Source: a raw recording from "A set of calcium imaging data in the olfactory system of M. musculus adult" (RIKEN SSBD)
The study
In vivo two-photon GCaMP imaging of sensory neurons, their axon terminals in glomeruli, and mitral/tufted cells, comparing activity during nasal airflow (natural breathing, artificial sniffing or continuous flow) and during odors at several dilutions. Narrow strips are scanned at about 28 Hz to follow single sniff cycles.

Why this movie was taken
It is one trial of a series that also includes increased nasal airflow; it was not selected for what it shows. Odor: amyl acetate 1:2000 (inferred from the file label). The strip is olfactory bulb glomeruli, with signal inferred to be mitral/tufted cell dendrites; GCaMP variant and mouse line are not given. Artificial sniffing, one cycle per 0.6 s (inferred). Stimulus times are not recorded; onset near 43 s is an estimate from sampled trials of the series, and the end is unknown. Both panels show the same 453 x 24 µm strip. Top: gray fluorescence. Bottom: dF/F against the mean of 36-41 s, blurred: black no change, red +30%, yellow +80%, white +150% or more, blue -25%, cyan -50%. Detector offset was not subtracted. 272 frames, 0.103 s apart, each the mean of 3 scans, cover 36.0 to 63.8 s of a 70 s recording. No motion or bleaching correction, so movement can mimic signal changes.

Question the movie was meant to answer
Does calcium signal in this strip change during the odor trial, and if so when, where, in which direction, and with any relation to the sniff cycle?

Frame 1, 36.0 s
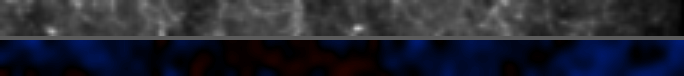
The strip crosses the glomerular layer of a living mouse's olfactory bulb, where axons of sensory neurons expressing the same odorant receptor converge on glomeruli and release glutamate onto the apical dendrites of mitral and tufted cells. Calcium entering the active dendrites brightens GCaMP, so the signal, inferred to come from these cells, reports excitation indirectly. Periglomerular and short-axon cells add inhibition, allowing a glomerulus to be driven or suppressed. Each artificial sniff, about every 0.6 s, draws air over the epithelium; in other work, airflow alone can pace the bulb because many sensory neurons are also mechanosensitive. The trial asks how amyl acetate changes that rhythm.

The dendrites are now at rest with respect to odor, about 7 s before the estimated onset. Resting GCaMP outlines fine processes and a few bright spots, probably thick dendrites or small somata, within a mottled neuropil that fades toward one end. Fluorescence lies slightly below its baseline mean over much of both flanks and slightly above it in patches near the middle, all well short of 30%. This single 0.1 s sample could catch different glomeruli at different sniff phases, but noise or slight tissue movement would look the same.

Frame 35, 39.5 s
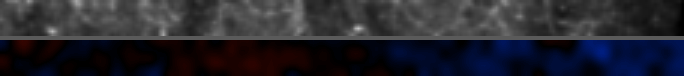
The mitral and tufted dendrites are still in their pre-odor state, and part of the strip already follows the sniff cycle. A territory roughly 100 µm wide toward the dim end swings by about 4% either side of its mean, with crests near 36.3, 36.9, 37.4, 38.1, 38.7 and 39.3 s, close to the inferred 0.6 s period. The dim end keeps the same period and crests slightly earlier. The middle territory next to the dark gap moves more weakly and peaks about 0.24 s later, close to half a cycle. Airflow-driven receptor input reaching each glomerulus with its own delay probably produces this; in other work, receptor terminals and output neurons lock to the sniff rhythm with differing phases (PMC7378796).

The flank opposite the dim end shows little of this rhythm. It rises by about 5% around 37.7 s and is slightly below its mean by 38.9 s, with no sustained response.

Processes and bright spots hold their positions, so sideways movement contributes little. A small sniff-paced focus change is harder to exclude, but the patch between these two territories shows almost no rhythm, which argues against a uniform one.

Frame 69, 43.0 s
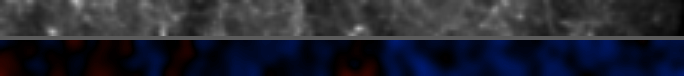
The mitral and tufted dendrites have still not entered a recognizable odor response, even at the estimated onset. The territory toward the dim end keeps following the sniff, with crests every 0.6 s from 39.9 to 42.9 s, and its neighbours keep their delays relative to it. That persistence supports a fixed phase difference between glomeruli, as expected if each receives airflow-driven input at its own delay.

The flank away from the dim end stays loosely coupled to this rhythm, with brief rises of about 3% near 40.6 and 42.3 s. The dendrites next to the dark gap run about 2% high from 41.4 to 42.5 s, then drop below their mean at 43.0 s.

In the last second or so the sniff crests of the territory toward the dim end shrink, and its average over a cycle slides to about 5% below baseline. Sniff-to-sniff variation in airflow drive, local inhibition or slight focus drift could cause this; it is too small and too early to be read as odor-evoked inhibition.

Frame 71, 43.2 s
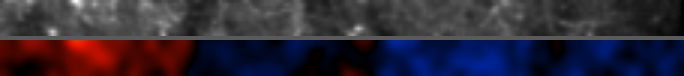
The mitral and tufted dendrites in the flank away from the dim end have just been strongly excited, probably by the first sniff carrying amyl acetate. They stay near baseline through 43.1 s, then rise together within about 0.1 s, mostly by less than 30% but slightly more at the hottest spot. The rise stops sharply at a dark gap in the neuropil, about 125 µm from the strip's end. That extent would suit one large glomerulus or two neighbours, as expected if synchronous receptor-neuron input drives dendrites sharing a glomerulus. Landmarks hold still, making movement an unlikely cause.

Calcium beyond the middle sinks a little further, still short of -25%. This dip was present before the flank rose, so the flank's visible activation cannot have started it; a falling sniff phase or independent inhibition could. Because this flank also rose weakly before odor, an unusually strong airflow response remains possible until later sniffs are seen.

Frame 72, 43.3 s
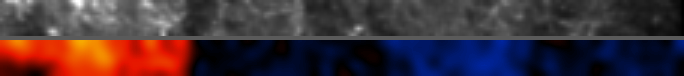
The mitral and tufted dendrites in the responding flank keep loading calcium. Within another 0.1 s most of the territory passes 30%, and its hottest patches reach roughly 60%. Strength alone does not separate odor from airflow, because in a companion trial of the same strip increased nasal airflow excites this flank from the same moment. There, however, the territories toward the dim end rise with it, whereas here they do not. That selectivity makes odor-evoked receptor-neuron input the likelier cause. The climb probably combines continued glutamate-driven depolarization and spiking with GCaMP's own lag behind calcium.

The response grows in strength but not in extent. Its border at the dark gap stays put, as expected if excitation is confined to dendrites sharing a glomerulus. Inside, one corner at the strip's end stays close to baseline, so some dendrites or surrounding tissue there are little recruited.

Beyond the gap, the shallow dip does not deepen further. That gives no clear sign yet of lateral inhibition triggered by this flank, though GCaMP reports falling calcium slowly and could hide a brief effect.

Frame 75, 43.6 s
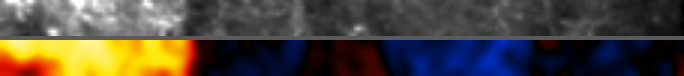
The mitral and tufted dendrites of the responding flank are still accumulating calcium about 0.4 s after the rise began. The territory now averages about 75% and its hottest patches exceed 100%, with each step smaller than the one before. Such slowing would suit a waning first-sniff drive, calcium clearance catching up with entry, or GCaMP's own kinetics. No fall has appeared, so sniff locking of this response cannot yet be judged.

The corner that was little recruited now climbs to roughly 30%, so it is better described as late or weakly driven; blurred signal from its neighbours may contribute. The border at the dark gap still holds.

Beyond the gap, a small middle patch edges to about 4% above baseline. The territory next to it, toward the dim end, misses the sniff crest due near 43.5 s and stays about 10% below baseline, with an outline that hints at a separately regulated glomerulus. It was already sliding down before the flank responded, but the missing crest comes after, so interneuron inhibition recruited by odor or a loss of airflow-driven receptor input could now hold it low. In the companion airflow trial this same territory rises instead.

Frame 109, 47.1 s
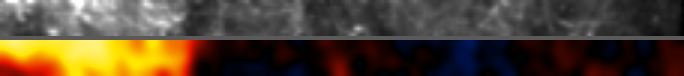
The mitral and tufted dendrites of the responding flank reach their peak near 44.0 s and then decline while being recharged by every sniff. The territory averages about 98% at the peak, with hottest patches near 140%, and falls to about 70% by 47.1 s. On this decline rides a regular ripple, with crests near 44.5, 45.2, 45.8, 46.4 and 47.0 s and drops of roughly 10-20%. Its 0.6 s spacing matches the inferred sniff period, so each sniff probably renews receptor-neuron input before calcium clears. The ripple is several times larger than this flank's pre-odor rhythm although its fluorescence has less than doubled, which movement of brighter tissue would not explain.

Dendrites beside the dark gap fall from about 80% to 57%, a little faster in proportion than the hottest area. Receptor adaptation or presynaptic inhibition could cause the decline.

The middle patch holds a weak rise of about 7% with no visible ripple, and the dim end rises by about 5% with sniff-timed crests. The territory between them stays about 4% below baseline; its near-disappearance at 44.2 s is a sniff crest. Excitation of the flank thus coincides with lowered calcium there, through inhibition or reduced airflow drive.

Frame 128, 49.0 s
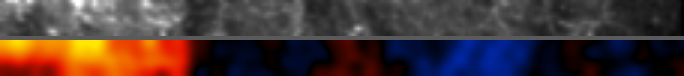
The mitral and tufted dendrites of the responding flank keep losing part of their calcium load from sniff to sniff. Crests fall from about 66% at 47.6 s to 59% at 48.7 s, and the troughs between them reach about 42% just after 49.0 s. The hottest area swings between roughly 100% at the 48.7 s crest and 80% near the 49.0 s trough, and dendrites beside the dark gap between about 41% and 34%. The dips at 48.4 and 49.0 s lie close to consecutive troughs of the regular 0.6 s rhythm, so the fall at 49.0 s overstates the slower decline. Receptor adaptation or presynaptic inhibition of receptor-neuron terminals could weaken the drive; no abrupt drop marks an end.

Beyond the gap, the territory roughly 100 µm wide toward the dim end keeps its sniff rhythm around a lowered level, and its average sinks from about -4% to nearly -8% by 49.0 s. Delayed interneuron inhibition or reduced airflow drive could cause this. The adjoining middle patch stays about 5% above baseline, arguing against uniform bleaching or a uniform focus change.

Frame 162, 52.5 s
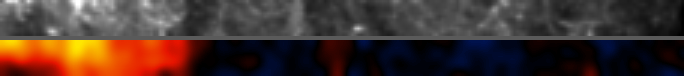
The mitral and tufted dendrites of the responding flank settle into a slowly declining, sniff-paced plateau. Crests every 0.6 s ease from about 56% to 45% and troughs from about 42% to 34%. The hottest spots average near 75-80%, while dendrites beside the dark gap decline to about 27%. Receptor-neuron drive has probably adapted to a lower level that each sniff renews, though presynaptic inhibition could also reduce it. No sharp fall marks odor offset.

The territory toward the dim end stays lowered throughout, averaging 5-7% below baseline while its sniff rhythm continues. It lies closer to its mean at 51.9 and 52.5 s because those moments are sniff crests, so this is not a recovery. A lowered level with a preserved rhythm suggests that airflow input still arrives there but is reduced or countered by inhibition.

The middle patch loses its weak rise, from about 5% near 50.5 s to less than 1% by 52.5 s. Its excitation, slow and without visible sniff rhythm, probably adapts separately from the flank's.

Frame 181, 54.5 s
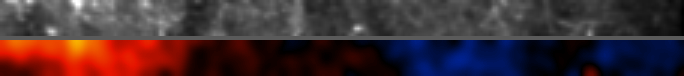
The mitral and tufted dendrites of the responding flank hold their adapted response, with each sniff still reloading them. Crests at 52.9, 53.5 and 54.2 s stay near 44-47%, and the troughs at 53.9 and 54.5 s fall to about 31% and 27%. These two lows are ordinary troughs of the 0.6 s ripple, so 54.5 s is not odor offset. At that trough the hottest spots are near 60% and dendrites beside the dark gap near 17%. Calcium clearing between sniff-driven pulses of receptor input would explain the pattern.

Tissue movement explains less of it. The flank's border softens slightly in the troughs, but sideways displacement stays well below 1 µm and the middle patch does not share the rhythm. A small sniff-paced focus change could still add to the swings.

The territory toward the dim end remains lowered by about 5-6% on average, with its own sniff crests still short of baseline. Interneuron inhibition or reduced airflow drive probably contributes, though slow focus drift is not excluded.

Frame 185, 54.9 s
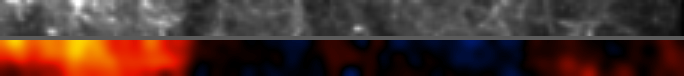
The mitral and tufted dendrites of the responding flank reload once more, rising from about 27% at the 54.5 s trough to about 40% at 54.8 s. Hottest spots climb from about 60% to above 70%, and dendrites beside the dark gap from about 17% to 27%. The crest falls 0.6 s after the previous one, as expected if a fresh sniff renews receptor-neuron input onto dendrites whose calcium had partly cleared. The climb is much slower than the onset, as a weaker, adapted drive would give.

The other territories take their own sniff crest at nearly the same time. The dim end moves from slightly below baseline to about 6% above it, and the lowered territory beside it rises from about -9% to -2%, lagging the flank by about 0.1 s. That lag matches the delay these territories keep throughout the odor response, so it need not mean local inhibition is easing. Processes there also look crisper at the crest, partly because active dendrites brighten more than their surroundings, although slight refocusing may contribute.

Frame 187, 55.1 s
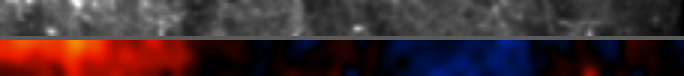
The mitral and tufted dendrites of the responding flank lose calcium signal again after their latest sniff crest. The territory falls from about 38% to 25%, its hottest spots from above 70% to about 53%, and dendrites beside the dark gap from about 28% to 17%. The fall begins on time in a series of crests 0.6 s apart, so it continues the sniff-paced clearing seen throughout the plateau, although its level is already slightly below the previous trough.

The territory toward the dim end falls with it, from about -2% to -7%, and its lowered area again spans roughly 100 µm. The dim end loses most of its rise. Shared loss of airflow drive between sniffs would explain falls this close together. The middle patch changes little, so a uniform focus shift is less likely than a neural or uneven mechanical cause.

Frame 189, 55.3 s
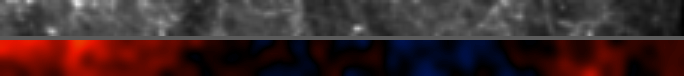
The mitral and tufted dendrites of the responding flank fail to reload on the sniff now due, the first sign that odor drive is ending. After the 54.8 s crest the next upstroke should have begun by about 55.1 s, yet calcium keeps falling, from about 25% to 16%, well below every earlier trough. The hottest spots drop to roughly 35%, and dendrites beside the dark gap to about 10%. Calcium clearing without renewed receptor-neuron input, filtered by GCaMP's slow decay, would give this smooth fall.

The other territories keep the beat. The dim end rises to about 7% above its mean, and the lowered territory beside it climbs from -7% to -2%, both on their usual sniff schedule. Airflow therefore probably still drives the bulb while the odor component is lost from the flank. Crisper processes there allow some refocusing, but the timing fits the continuing rhythm.

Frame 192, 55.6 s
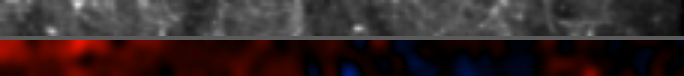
The mitral and tufted dendrites of the responding flank keep losing calcium without a rebound, so the end of effective odor drive is now much more likely than another sniff trough. From 55.3 to 55.6 s the territory falls from about 16% to 10%, beside the gap to roughly 5%, and only small patches stay near 25-30%. The crest due near 55.4 s is missing, and calcium is probably being cleared with little fresh receptor-neuron input. Odor removal would explain this better than adaptation, which had been gradual.

The territory toward the dim end does the opposite. Its sniff crest at 55.4-55.5 s passes about 2% above baseline, the first to do so clearly since odor drive began, before it falls again. The flank's loss of drive and this release coincide, as expected if inhibition or reduced receptor input held this glomerulus down during odor. So fast a swing is no larger than its pre-odor sniff rhythm, so movement need not be invoked. Dendrites next to the dark gap rise to about 5% near 55.6 s, later in the cycle, as before.

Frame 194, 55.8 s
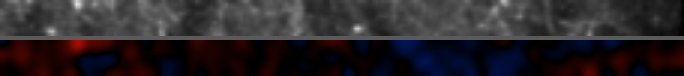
The mitral and tufted dendrites of the responding flank have now lost nearly all their odor-evoked calcium signal, so effective amyl acetate drive has probably ended. Within 0.2 s the territory falls from about 10% to 3%, without a rebound, and the main exception, near 20%, overlies a bright spot that may be a thick dendrite or soma. A larger compartment clears calcium more slowly, though movement of a bright edge could look similar. Small patches slip just below their mean. A brief post-odor undershoot is possible, but they are no larger than noise. In the companion airflow trial the same flank falls over the same second, which suggests that both stimuli end near 55 s.

Beyond the gap, the territory toward the dim end sinks to about -5% at 55.7 s and begins to recover by 55.8 s. This is the trough due after its 55.4 s sniff crest, so it gives no evidence of lingering inhibition. The dim end dips briefly and recovers at about the same time, so airflow still paces both after the flank has emptied.

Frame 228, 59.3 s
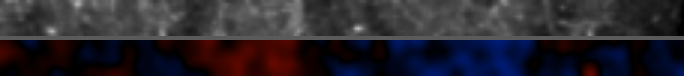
The mitral and tufted dendrites of the flank show one small lift to about 6% near 56.5 s and then stay within a few percent of baseline to 59.3 s, so effective amyl acetate drive has ended. That lift coincides with sniff crests elsewhere and could be residual odor or airflow input. The slight fall below the mean around 58.2-58.7 s is too little to establish post-odor suppression.

The territory toward the dim end is no longer held down. Its sniff crests return with the usual 0.6 s spacing and reach 7-10% until about 57.9 s, with its average 3-4% above baseline, before it settles back near zero. Release from odor-linked inhibition or recovered airflow drive could produce this rebound. Its low level at 59.3 s, about -6%, is one sniff trough.

Just beyond the dark gap, a territory about 70 µm wide averages 2-4% above baseline and follows the sniff more strongly than before, cresting about half a cycle after its neighbour. It crests at 59.3 s, as the other bottoms out. Its border and opposite phase suggest a separate glomerulus. These different trends argue against uniform bleaching, though uneven focus drift remains possible.

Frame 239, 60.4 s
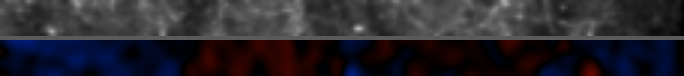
The mitral and tufted dendrites of the flank still do not reload, so odor-evoked excitation remains over. Their calcium signal stays slightly low, then slips to about 4% below its mean at 60.4 s; one such sample cannot establish post-odor suppression.

The roughly 100 µm territory toward the dim end keeps following the sniff. It is low at 59.3 s, crests near 59.6 s, falls again near 60.0 s and crests at 60.2 s, by about 6% either way. These crests fall 0.6 s apart and keep the phase seen before and during odor, so airflow-paced input to one glomerulus is the likeliest cause. Fine processes sharpen at the crests, so sniff-paced refocusing may add to the swing.

Just beyond the dark gap, the neighbouring territory stays about 3% raised and peaks between those crests, consistent with a glomerulus receiving airflow input later in the cycle.

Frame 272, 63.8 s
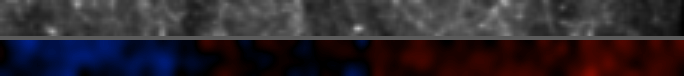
The mitral and tufted dendrites of the responding flank end the movie slightly below their pre-odor calcium level, by 2-8% in every sample from 60.4 to 63.8 s. That persistence makes lasting post-odor suppression or reduced airflow drive more plausible, although local bleaching or focus drift could do the same. In the companion airflow trial this flank falls further, to about 13% below baseline, within about a second of the drive ending.

The roughly 100 µm territory that was lowered during odor now swings above baseline. After a trough at 61.1 s its sniff crests grow from about 5% at 61.4 s to 9-10% at 62.7 and 63.2 s, with a trough between each, so this is a growing sniff rhythm on a raised average and not one slow climb. Stronger airflow drive, easing inhibition or greater network excitability could raise it. The dim end joins with raised sniff crests after 63 s, and slight refocusing may contribute.

The neighbour beside the gap keeps only a weak rise of 1-2%. The large odor response is clear in the flank alone, while sniff-paced calcium continues in other territories.

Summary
Receptor neurons carrying the same odorant receptor converge on a glomerulus and excite its mitral and tufted dendrites, while local interneurons can suppress them. GCaMP follows the resulting calcium, inferred here to be dendritic. Before odor, a roughly 100 µm territory and the dim end beside it already swing by 3-4% either way every 0.6 s, probably paced by airflow. At about 43.2 s the dendrites in one flank, roughly 125 µm long, load calcium together and peak at 44.0 s near 98%, with hottest spots near 140%. The response stops at a dark neuropil gap, as expected if dendrites of one or two glomeruli share the input; typical glomeruli are about 78 µm across (PMC12686850). It then declines to about 40% by 52-54 s, probably as receptor drive adapts, with a 10-20% ripple on every sniff. The last crest is at 54.8 s; the next is missing and the signal empties by 55.8 s while other territories keep the beat, so odor drive has probably ended and airflow continues. A small middle patch rises by about 7%. The 100 µm territory averages 4-8% below baseline during odor and rebounds after it. The flank ends slightly below baseline.

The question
Yes. The flank's calcium rises at 43.2 s, stays high to 54.9 s, is largely lost by 55.6 s and is about 5% below baseline at 63.8 s. Stable landmarks and the fixed border make movement an unlikely cause. Odor is the likeliest cause: in a companion trial increased airflow lifts this flank too, but also lifts the territories toward the dim end, which here do not share the flank's onset. Suppression in the 100 µm territory is small; its expected sniff crest fails near 43.5 s and returns above baseline at 55.4 s. Its average was already sliding in the second before onset, so odor cannot explain all of it. The relation to the sniff cycle is clear: 19 successive flank crests from 44.0 to 54.8 s average 0.6 s apart, and territories keep their own phases, one about 0.24 s behind another, before, during and after odor. Without a sniff trace, absolute phase is unknown, and sniff-paced focus change may add to the smaller swings.

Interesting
1. Glomeruli keep different sniff phases, and the same phases return in the airflow trial. Airflow input with glomerulus-specific delays would explain this. Confidence is moderate to high. A recorded sniff trace with a calcium-independent reference fluorophore, and trials with airflow stopped, would test it.

2. The 100 µm territory is lowered during odor yet excited by airflow, and its release coincides with the flank's collapse. Interglomerular inhibition or reduced receptor drive could cause this. Confidence is moderate. Imaging receptor terminals, then blocking GABA receptors locally, would separate them.

3. The flank sits 2-8% below its pre-odor level from 60.4 s. In the airflow trial every territory that falls below baseline had been excited first, which hints at post-excitation suppression, but bleaching, drift or reduced airflow remain possible. Confidence is low to moderate. Longer recordings and stimulus-free controls would distinguish these.

